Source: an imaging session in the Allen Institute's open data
# A motor cortex neuron that stalled the task it controlled

One neuron in the motor cortex of a mouse was given control of a water port. When the cell was active during a trial, the port moved towards the mouth. The cell proved capable of far more activity than the task required, but its long bouts ran on between trials, when they earned nothing and kept the next trial from starting. Once it held up the task for 50 seconds.

Over 29 minutes the cell showed no steady improvement. Rewards came in runs, and during those runs about half of the recorded neighbours changed their activity too, some upwards and some downwards. This session in one mouse is best read as a circuit moving in and out of a state that happens to pay, without precise control over one cell.

## The circuit and the task

The 21 recorded cells lay 125 µm deep in primary motor cortex, at the top of layer 2/3, in an eight-month-old female. Excitatory neurons carried the calcium indicator jGCaMP8s and were imaged about 19 times a second. Activity is given here as the percentage by which a cell's fluorescence exceeded its resting level, and includes some light from surrounding fibres. The experimenter picked the cells, so fractions describe this sample only.

Each trial began with the port withdrawing and a tone sounding. When the chosen cell, the conditioned neuron, exceeded a threshold, the port stepped forward at a rate that grew with its activity, reaching about ten steps a second in large bursts. About 11 steps, or 6 mm, within ten seconds made a hit, and a lick then released water. The next trial could not start until the cell had been quiet for half a second. The mouse made 39 hits in 104 completed trials.

Other work shows that mice usually improve at this task within tens of trials, and that the conditioned neuron gains more activity than most of its neighbours (Daie et al., 2026, preprint). This session had an addition. Every trial ended with a blue-light period, typically 2.5 seconds long, during which the cells could not be seen. The records call this photostimulation but do not say what it was meant to act on, or how much training the mouse had had.

## The conditioned neuron's bouts far outlasted the trials

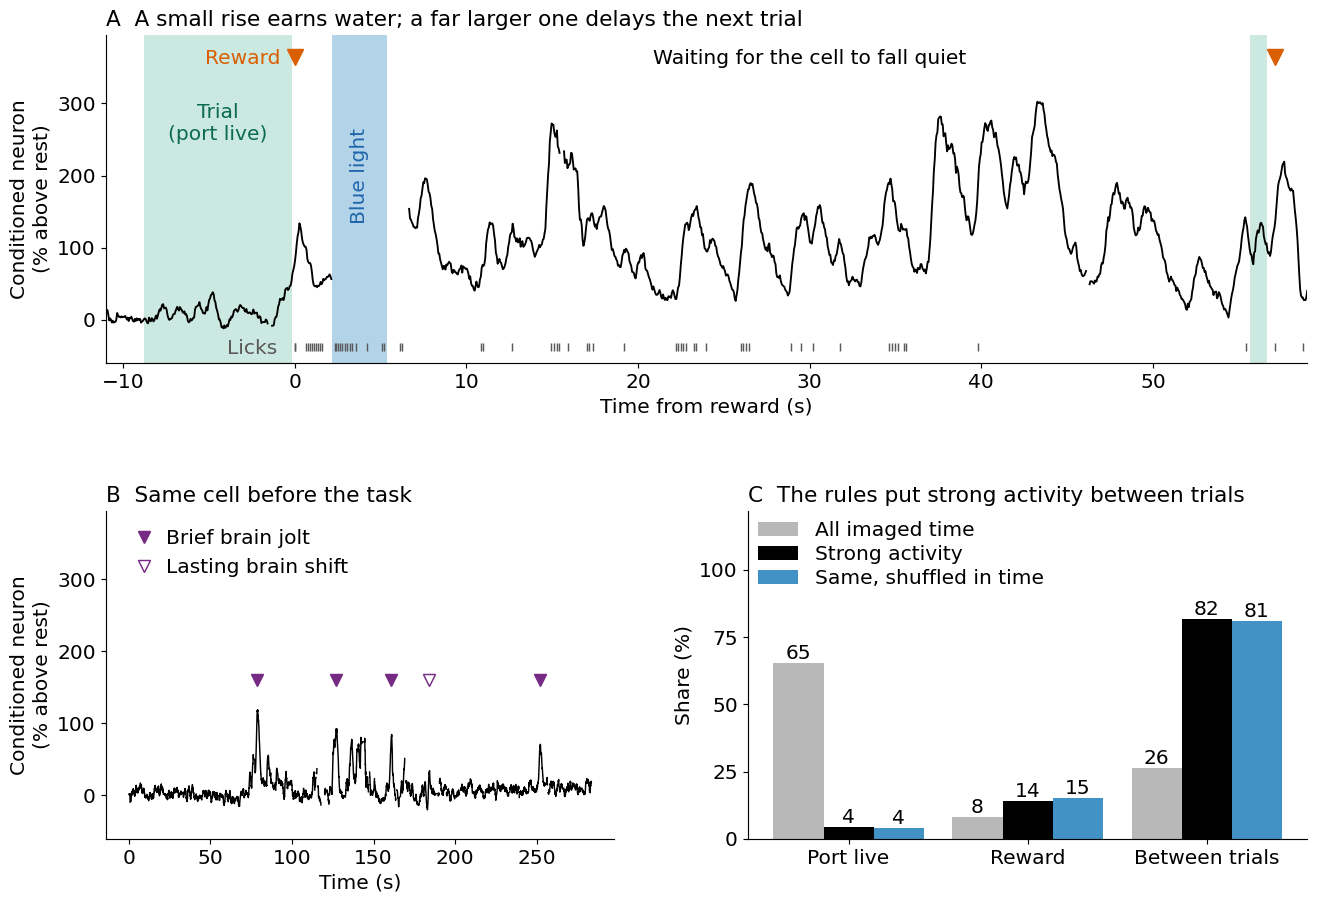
The wait from the end of the light to the next tone normally lasted two or three seconds. Seven times the conditioned neuron stretched it to between 12 and 50 seconds, using up 11% of the session. Through these waits the cell averaged 104% above rest, against 42% during successful trials, and it peaked at 288%. In the longest wait it surged every few seconds, which suggests repeated drive and rules out one slowly fading calcium signal.

Call the cell strongly active when its fluorescence, averaged over a second, was more than double its resting level. Only 4% of this strong activity fell while the port was under the cell's control, although those periods made up 65% of the imaged time. Another 14% came around reward, and 82% came between trials. This split comes from the rules, because strong activity ends a trial in about a second and prolongs a wait. The cell's own bouts, shuffled in time and replayed through the same rules, divide in the same way: 4%, 15% and 81%.

So the cell had no demonstrable preference for the waits. It simply did not switch off once its job was done. At a fixed moment just after the light, before any new trial could begin, it was still 39% above rest after hits, indistinguishable from its level during the trial itself. After misses it was at 8%, and the next tone did not raise it. Water was not required for a long wait, since two of the seven followed misses. Six of the seven led straight into a hit.

Daie and colleagues also found that lingering activity in the conditioned neuron lengthened the interval between trials, by about a second on average over learning. Here the same problem reached tens of seconds. A plausible explanation is that the cell was driven by a sustained bout of behaviour, such as fidgeting or searching for water, that the mouse had not tied to the trial. The light that preceded every wait may also have contributed.

## Success came in runs, with little sign of learning

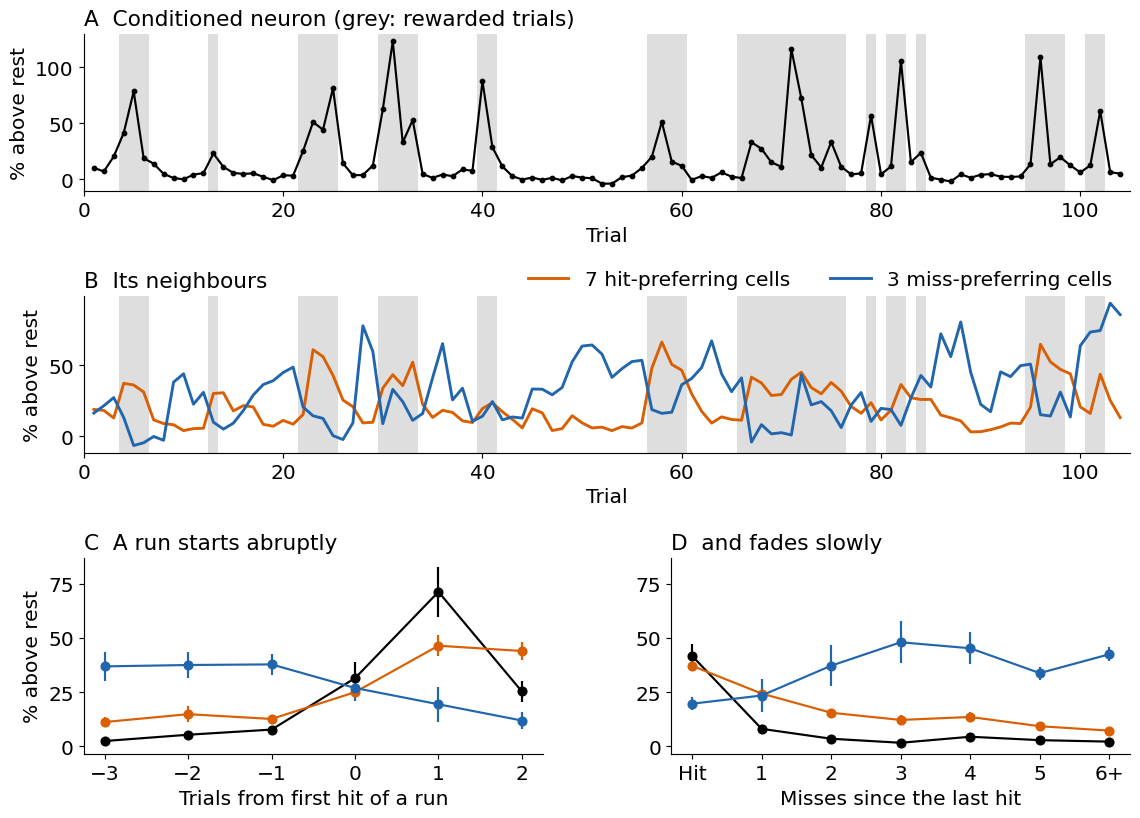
A hit followed a hit 69% of the time, but followed a miss only 19% of the time. The hits formed 12 runs, the longest of 11 trials, and one gap lasted 15 trials. Changes of threshold do not explain the clustering, which exceeded that of trials shuffled within each threshold setting (p about 0.0001).

The hit rate rose from 27% in the first half of the session to 48% in the second, which looks like learning. But with outcomes this streaky, such a difference arises by chance about one time in five, and the experimenter had made the task easier. The mouse hit on about two thirds of trials at the most lenient setting, and on one third after it was tightened again. The conditioned neuron itself averaged 18% above rest during first-half trials and 19% during second-half trials, with no trend (rank correlation −0.01). Counting the waits too, it rose from 21% to 33%, a change within chance. Hits did not get faster.

The cell therefore visited a rewarded level of activity repeatedly, from the fourth trial onwards, without settling there. Mice in other tasks alternate between engaged and disengaged states that last minutes and can be predicted from pupil size and movement (Hulsey et al., 2024). Something similar may have set the pace here.

## Two sets of neighbours traded places over about a minute

Seven of the 20 neighbours were more active on hits, averaging 37% above rest against 14% on misses. Three did the reverse, at 20% on hits and 37% on misses. About one cell would be expected to show either preference by chance. Groups chosen in one half of the session kept their preferences in the other half, though the evidence for the smaller group is weaker.

The change was asymmetric in time. The hit-preferring cells showed no build-up over the three trials before a run, then rose on its first and second hits. When the run ended they declined gradually: to 24% on the first miss, 16% on the second and 7% from the sixth onwards, about two minutes after the last reward. The miss-preferring cells recovered over two or three trials, roughly 30 to 40 seconds. These times far exceed the decay of the indicator. The neighbours thus carried a trace of recent success after the conditioned neuron had largely fallen quiet.

That trace did not foretell the next outcome in any useful way. The neighbours' activity just before a trial did separate coming hits from misses, scoring 0.71 on held-out trials, where 0.5 is chance and 1 is perfect. But knowing the previous outcome scored 0.75, and among trials with the same previous outcome the neighbours were at chance.

The brain moved nearly twice as much on hit trials, so the mouse was probably moving more. Image movement alone is unlikely to explain the cells' behaviour. Allowing for brain position, movement, drift and shared brightness lowered the groups' correlations with success from 0.74 to 0.55 and from −0.38 to −0.30. A real change of bodily state is the likelier cause. In deeper layers of motor cortex, movement excites some pyramidal neurons through a noradrenaline-dependent mechanism while others fire less (Schiemann et al., 2015). That the same mechanism operates in these superficial cells is a guess.

## Drinking quieted two thirds of the cells

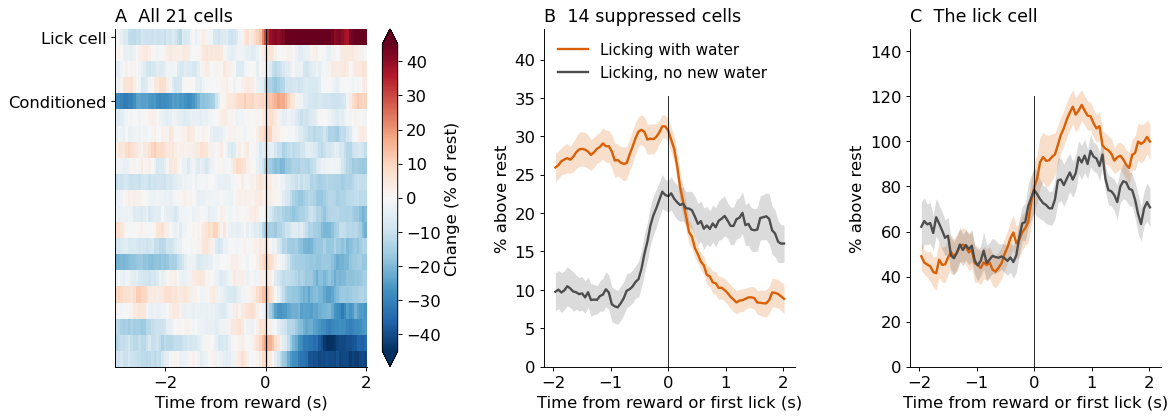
In the last few seconds before reward, six neighbours rose along with the conditioned neuron. When water arrived, those six and eight others dropped sharply. These 14 cells fell from 29% above rest to 9%, with half the fall complete in about 0.3 seconds. Their average dropped on 38 of the 39 rewards. Eight went below the level they had held several seconds earlier, so this was more than the end of a brief burst. The group included all three miss-preferring cells and five hit-preferring ones: cells that were opposed over minutes moved together over a second.

Only one cell rose reliably, from 52% to 101% above rest. The conditioned neuron dipped from 61% in the last half second before reward to 46% about a second after it, but remained far above rest.

Brief licking without water did not produce the suppression. The mouse made 30 such bouts away from the moment of reward. The cell that rose at reward rose in these too, so it is better called a lick cell than a reward cell. The 14 suppressed cells, however, went up, from 13% to 19%, and ended at twice their level during drinking. These bouts held about half as many licks and started from a lower level, but even the nine most sustained showed no drop. The brain shifted by one or two micrometres during drinking, but the size of the drop did not follow these shifts.

One explanation is that these cells follow movements of the limbs and body, which accompany attempts to get water and stop when the mouse settles to drink. Another is that reward recruits local inhibition. The session cannot separate the two.

## The start of a trial excited the neighbours mainly after success

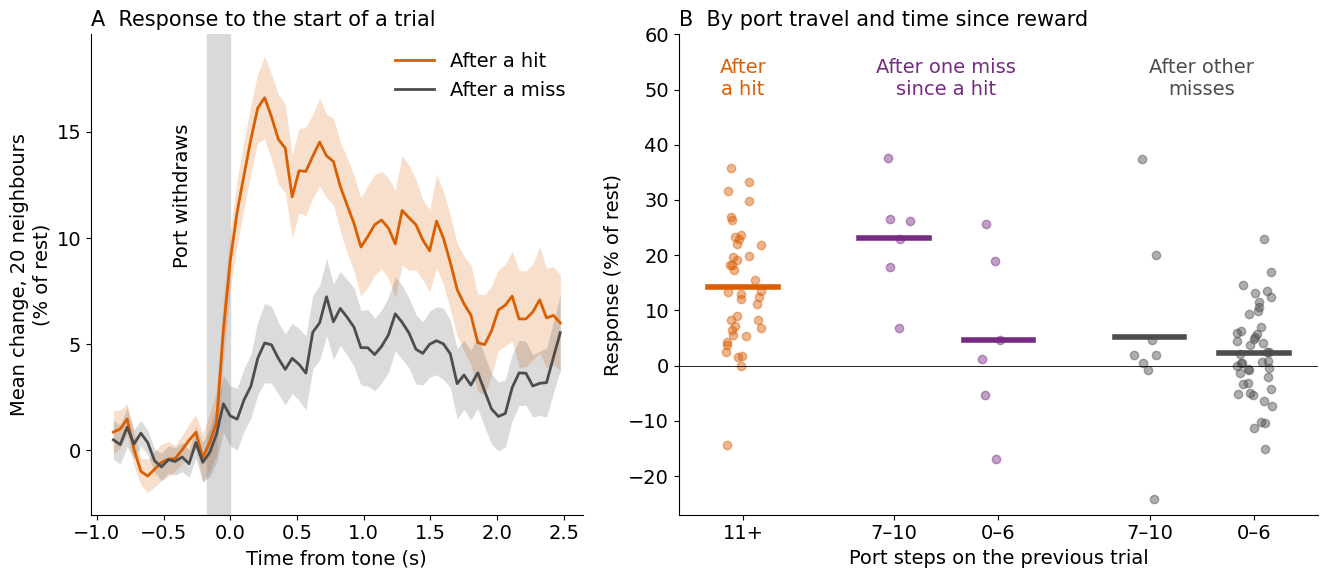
After a hit, the start of the next trial excited 14 of the 20 neighbours. After a miss it excited at most four, and after two misses in a row none responded reliably. The average response was 14% of resting fluorescence after a hit and 5% after a miss. It reflected the past and not the future: after a hit, it was 14% when the new trial would succeed and 13% when it would fail.

This looks like a memory of reward that amplifies the response to the tone, but the port offers a rival explanation. After a hit it has its full distance to withdraw, whereas after a typical miss it has about a third of that. After hits the response seemed to begin during the withdrawal, and it peaked only about 0.2 seconds after the tone. Near misses, of seven to ten steps, were also followed by a 13% response, although they delivered no water.

Port travel was not enough, however. The six near misses that directly followed a hit gave a response of 23%, but the other eight gave only 5%. Misses with fewer steps gave 2% to 5%. These few trials suggest that a large response needed both a nearby port and a recent reward. Perhaps the cells follow the mouse's reaction to the port being pulled away, and the mouse reacts only while engaged.

## Before the task, the same cell kept different company

In nearly five minutes of recording before the task, the conditioned neuron produced eight bursts, typically two or three seconds long and none longer than six. In the much longer task, ten of its 50 or so episodes lasted more than ten seconds. Before the task the brain was briefly jolted four times, by one or two micrometres, and the cell burst each time. It averaged 61% above rest at those moments and 10% otherwise, although one lasting shift of three micrometres brought only a small rise. This suggests that the cell was tied to some body movements before it controlled anything. During the task its link to such jolts was much weaker.

The pattern of correlations among all pairs of cells partly carried over into the task. Its similarity was 0.37, well above chance but below the 0.74 between the two halves of the task. The conditioned neuron was opposed to the miss-preferring cells equally in both periods (−0.33), so that opposition was not created by conditioning. The two groups of neighbours went from rising together (0.28) to opposing each other (−0.26), but they were chosen for opposite behaviour in the task, and in its long lick-free stretches they still rose together (0.15).

The conditioned neuron's closest partner also changed. The lick cell was almost silent beforehand and unrelated to it (−0.07), then became its strongest correlate (0.49). One earlier partner fell from 0.33 to −0.17, while another stayed near 0.3. New synapses are not needed to explain this. The task added licking and water, and with them inputs that the earlier recording probably never engaged.

## The port often moved without the neuron

On 54 of the 65 misses the conditioned neuron showed no clear burst, yet the port still advanced a median of four of the 11 steps needed. These trials account for 30% of all steps taken during trials. The threshold sat only 31% to 48% above rest, while the signal fluctuated by about 21% from one image to the next. Of the threshold crossings on these quiet trials, 82% lasted a single image, too brief for a typical calcium transient. Quiet trials yielded about two steps at the highest threshold and nearly seven at the lowest. One hit came with no detectable rise in the cell at all.

Much of the feedback that the circuit received was therefore probably measurement noise, which should make it harder to discover which activity pays. Whether noise also helped to start runs is unclear. The miss just before a run had brought the port a median of 8.5 steps, against four for other misses (p = 0.007). But three of those 12 misses contained real bursts, and among quiet trials, allowing for the threshold, the difference was within chance.

## A ramp that followed the light

During long strings of misses, nearly every cell brightened gradually through the trial, as if anticipating its end. The typical cell was 8% dimmer shortly after the blue light than about ten seconds later, and 19 of the 21 changed reliably in this direction. But a similar recovery, 9%, occurred during the seven long waits, when no trial had begun. A smaller, less consistent one followed test flashes before the task.

Most of the ramp therefore seems to be an after-effect of the light period. Blue light can reversibly dim jGCaMP8 indicators in cultured cells, though recovery there took minutes (Dynes et al., 2023), and recovery of the detector is another candidate. Longer flashes did not dim the cells more, which leaves the cause open. Some of the ramp may be neural, because it reached 17% in two cells and the brain moved more in the last two seconds of misses. With no light-free trials for comparison, the session cannot say whether the light contributed to the lack of learning.

## What the session suggests

The conditioned neuron had ample range to do this task, but its activity came in bouts that neither started with the tone nor stopped with the reward. Its successes came with a broad shift among its neighbours that began within a trial or two and took about a minute to fade. Finding a state that drives a cell may be an early step in learning to control it, with confining that state to the right few seconds a separate and harder one. This circuit appears to have reached only the first.

